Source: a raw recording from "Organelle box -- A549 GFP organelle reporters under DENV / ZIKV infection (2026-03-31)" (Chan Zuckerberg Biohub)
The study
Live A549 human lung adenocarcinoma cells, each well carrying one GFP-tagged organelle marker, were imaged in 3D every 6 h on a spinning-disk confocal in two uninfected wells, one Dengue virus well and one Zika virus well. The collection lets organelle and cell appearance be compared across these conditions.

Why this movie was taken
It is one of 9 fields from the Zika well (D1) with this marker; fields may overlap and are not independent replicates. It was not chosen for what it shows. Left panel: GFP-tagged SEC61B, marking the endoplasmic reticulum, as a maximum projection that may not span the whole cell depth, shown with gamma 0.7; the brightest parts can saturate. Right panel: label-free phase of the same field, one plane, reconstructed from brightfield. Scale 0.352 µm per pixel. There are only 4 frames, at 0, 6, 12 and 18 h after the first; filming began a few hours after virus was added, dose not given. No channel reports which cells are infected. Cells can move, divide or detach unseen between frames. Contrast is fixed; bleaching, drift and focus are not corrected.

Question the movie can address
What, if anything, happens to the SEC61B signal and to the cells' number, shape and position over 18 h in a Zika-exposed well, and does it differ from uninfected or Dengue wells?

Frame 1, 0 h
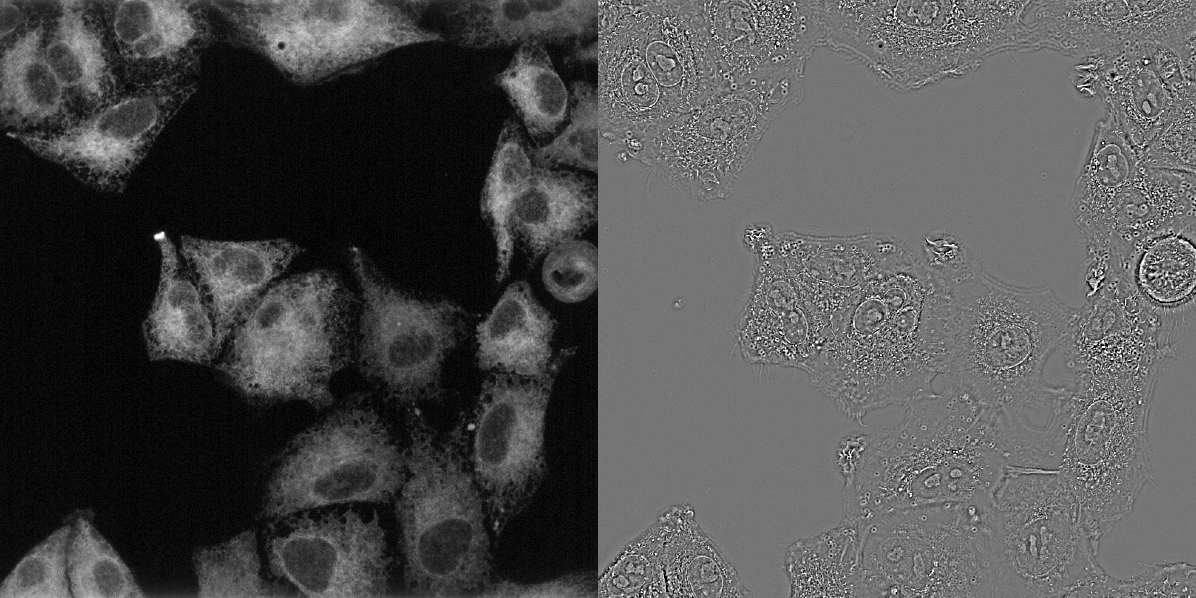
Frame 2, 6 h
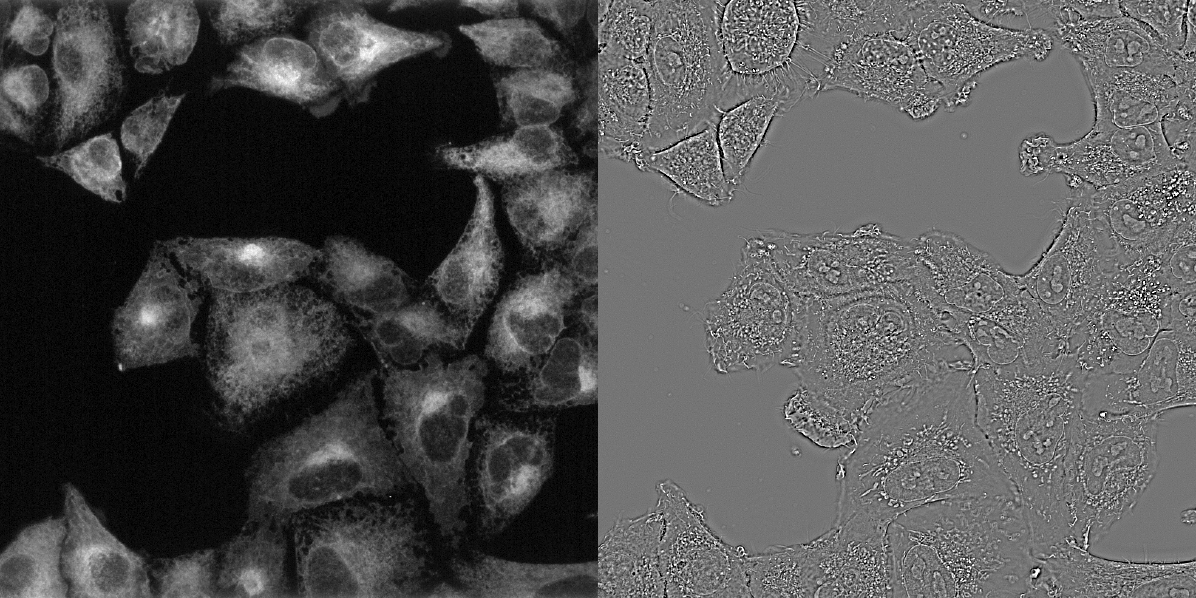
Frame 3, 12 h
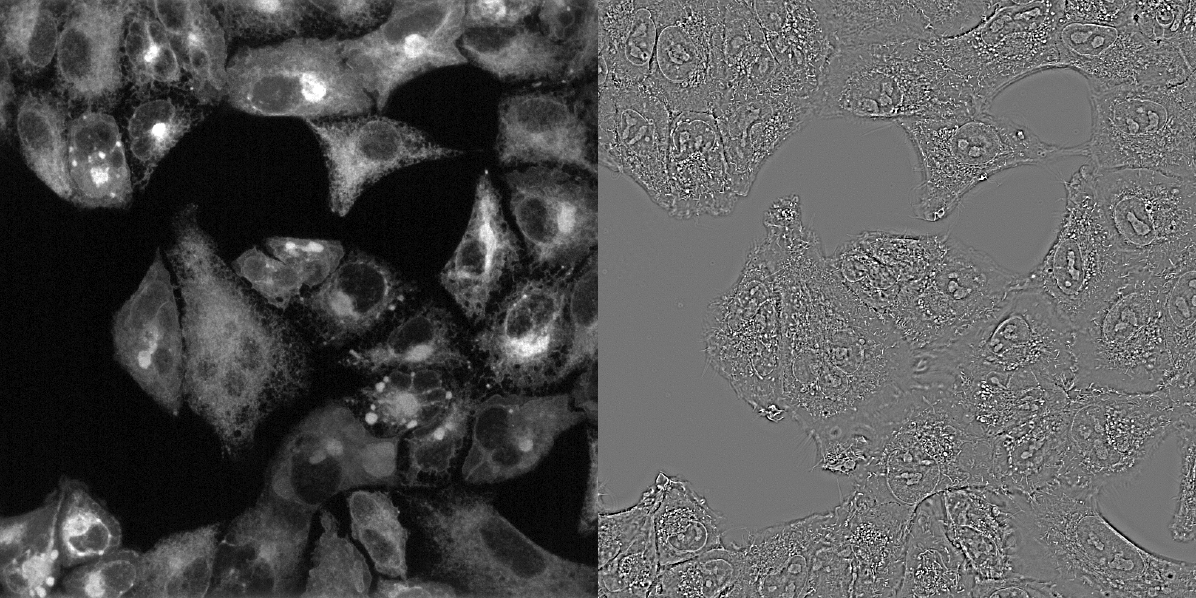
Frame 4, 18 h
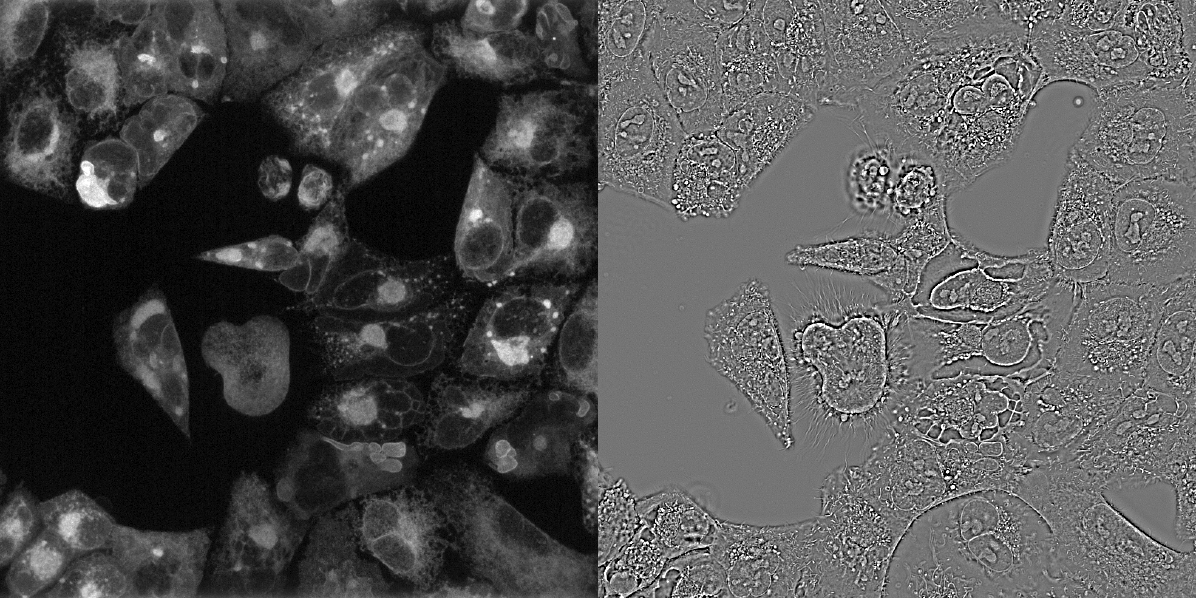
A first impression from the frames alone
The earliest cells to condense ER may shrink rather than vacuolate, suggesting two late outcomes. At 6 h the compact SEC61B patches lie in two cells at the island's left edge. At 12 h and 18 h, the cells nearest those places are narrow: one left of the large even-ER cell, and one cleft at 12 h and spindle-shaped at 18 h. They carry smooth bright bodies, and neither shows the large clear spaces seen in phase. The central cells, whose patches were still diffuse or absent at 6 h, are the ones with sparse peripheral ER and clear spaces at 18 h. If the identities hold, time since ER condensation does not alone predict vacuolation. Cells could follow separate shrinking and swelling routes, perhaps set by viral load, stress response or position at a free edge. The identities are inferred across 6 h gaps.

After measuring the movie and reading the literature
Early ER-clumping cells do not reliably shrink
In a Zika-exposed well, 3 of 7 cells whose internal membrane network clumped early later covered over a quarter less area, but two of those three measurements are doubtful and others kept or gained area, so early clumping cannot be said to lead to shrinking.

What cannot be tested comes first: with frames 6 h apart, the cell that matters most, B, cannot be followed with confidence, and no channel shows infection.

Zika virus gathers the endoplasmic reticulum (ER) beside the nucleus (PMC10754076), and vacuoles and several kinds of cell damage are known in infected cells (PMC9555206). The first reader asked whether cells that gather ER earliest shrink instead of forming vacuoles.

The starting picture is mostly right. At 6 h, A and B hold compact patches. Later, narrow cells with smooth bright bodies lie near their places without clear spaces, while two central cells, D and E, have thin peripheral ER and clear spaces. But A and B are not alone: H, K and L also had patches, and a local detector finds one in E.

I measured seven early condensers, four here and three in other Zika fields. From 6 to 18 h, three lost more than a quarter of their footprint: B (64%), K (36%) and a ZIKV_2 cell (28%). A, L and a ZIKV_8 cell changed by 12% or less, and a ZIKV_0 cell grew by 19% and probably formed clear spaces. Two of the three losses are doubtful. B's spindle and an adjoining body together match the earlier cleft object, as a split would give, and the ZIKV_2 cell is partly covered. K's loss stands, within hand-outline error. The largest retraction was in C, which never formed a compact patch.

Some evidence favours the reader. D and E nearly doubled in area while A, B and K fell. D and E may be new sisters of one cell seen at 0 h, which would start small and spread, but that too is untested. The weaker statement, that time since condensation does not alone fix vacuolation, fits A, K and L, which show no clear spaces 12 h after their patches; a longer delay is not excluded.

The ER condensation itself is robust here: no patches at 0 h and 14-25 per Zika field at 18 h, also present in one Dengue field and absent in one uninfected field. The maximum projection could lower some footprints, and the single phase plane could hide clear spaces; neither readily explains patches that the uninfected field lacks.

Two ER appearances, smooth with several bodies or sparse with clear spaces, may be routes or stages; their measures overlap. The record reports no fates. Imaging every 10-15 min with an infection reporter would decide.

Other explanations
1. Early condensation leads to shrinking, later condensation to swelling. For: A, B, K fell and D, E grew. Against: A ends no smaller than at 0 h; B may be a split; L and the ZIKV_8 cell barely change; the ZIKV_0 cell condensed early, grew and has clear spaces; E had a detectable patch at 6 h; H's area later holds the honeycombed cell. About 10%.
2. Every condensed cell vacuolates after one fixed delay. For: clear spaces appear late. Against: A, K and L have none 12 h after a patch. A longer delay is not excluded. About 10%.
3. Two ER appearances as separate routes: smooth ER with several bodies, or sparse ER with one patch and clear spaces. For: visible in checks. Against: near-empty fractions meet (5-25% against 24-47%), CV overlaps (0.44-0.55 against 0.42-0.53), phase texture does not separate them; they may be stages. About 15%.
4. Division confound: one cell at 0 h (x410,y340) lies where D and E are at 6 h, so D and E may be new sisters, small at 6 h and then spreading. This would explain both their growth and their weaker patches. Untested; about 40%, and compatible with the best explanation.
5. Edge retraction, migration or crowding narrows A and B and lowers K's footprint. Untested; about 40%, also compatible.
6. Imaging: the GFP is a maximum projection that may miss part of the depth, so dim thin edges or overlap can lower a footprint, and phase is one plane, so clear spaces elsewhere in depth could be missed. This could affect B, K and the ZIKV_2 cell; it is unlikely to make the patches, which are absent in the uninfected field.

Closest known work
Nearest opened: PMC9555206 (passages). Zika-infected neural progenitors form vacuoles (217 of 247 infected cells) and also show necrosis and apoptosis; it cites Monel et al. 2017 for ER-derived vacuolation and paraptosis-like death in HeLa cells, fibroblasts and astrocytes. Same: vacuolation with mixed outcomes. Differs: cell type; the passages read do not link outcome to the time of ER condensation.
PMC10754076 (passages opened): live super-resolution imaging of Zika ER clusters that grow, merge and converge beside the nucleus, about 16-28 h after infection. Same: compact perinuclear ER. Differs: marker; no outcome per cell in the passages read.
PMC9640912 (passages opened): single-cell live ER imaging in Dengue infection; no shrinking or vacuole outcomes in the passages read.
PMC7708840 (abstract only): dense central ER matrices in Zika infection.
PMC5470047 (Monel et al.): tried, not in the open collection.
Left as new: only the per-cell order of ER condensation and later shape, which these data do not establish.

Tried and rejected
My first draft said that early condensers stay spread and called the finding not real; measuring K, L and three cells in other fields showed 3 of 7 losing over a quarter of their footprint, so I narrowed it. Phase texture (interior median 42-55 in vacuolated cells, 39-48 in A, B, K, L and C) did not separate them, so vacuolation was judged by eye. ER evenness (CV) did not separate the groups either. A fixed-crop roster of 16 strong patches, 4 per field, had cells leaving the crop and ambiguous links, so no rate or statistical test is given. Two undocumented folders were listed by one script but support no claim here; their conditions are unknown to me. Only one uninfected and one Dengue field were opened.

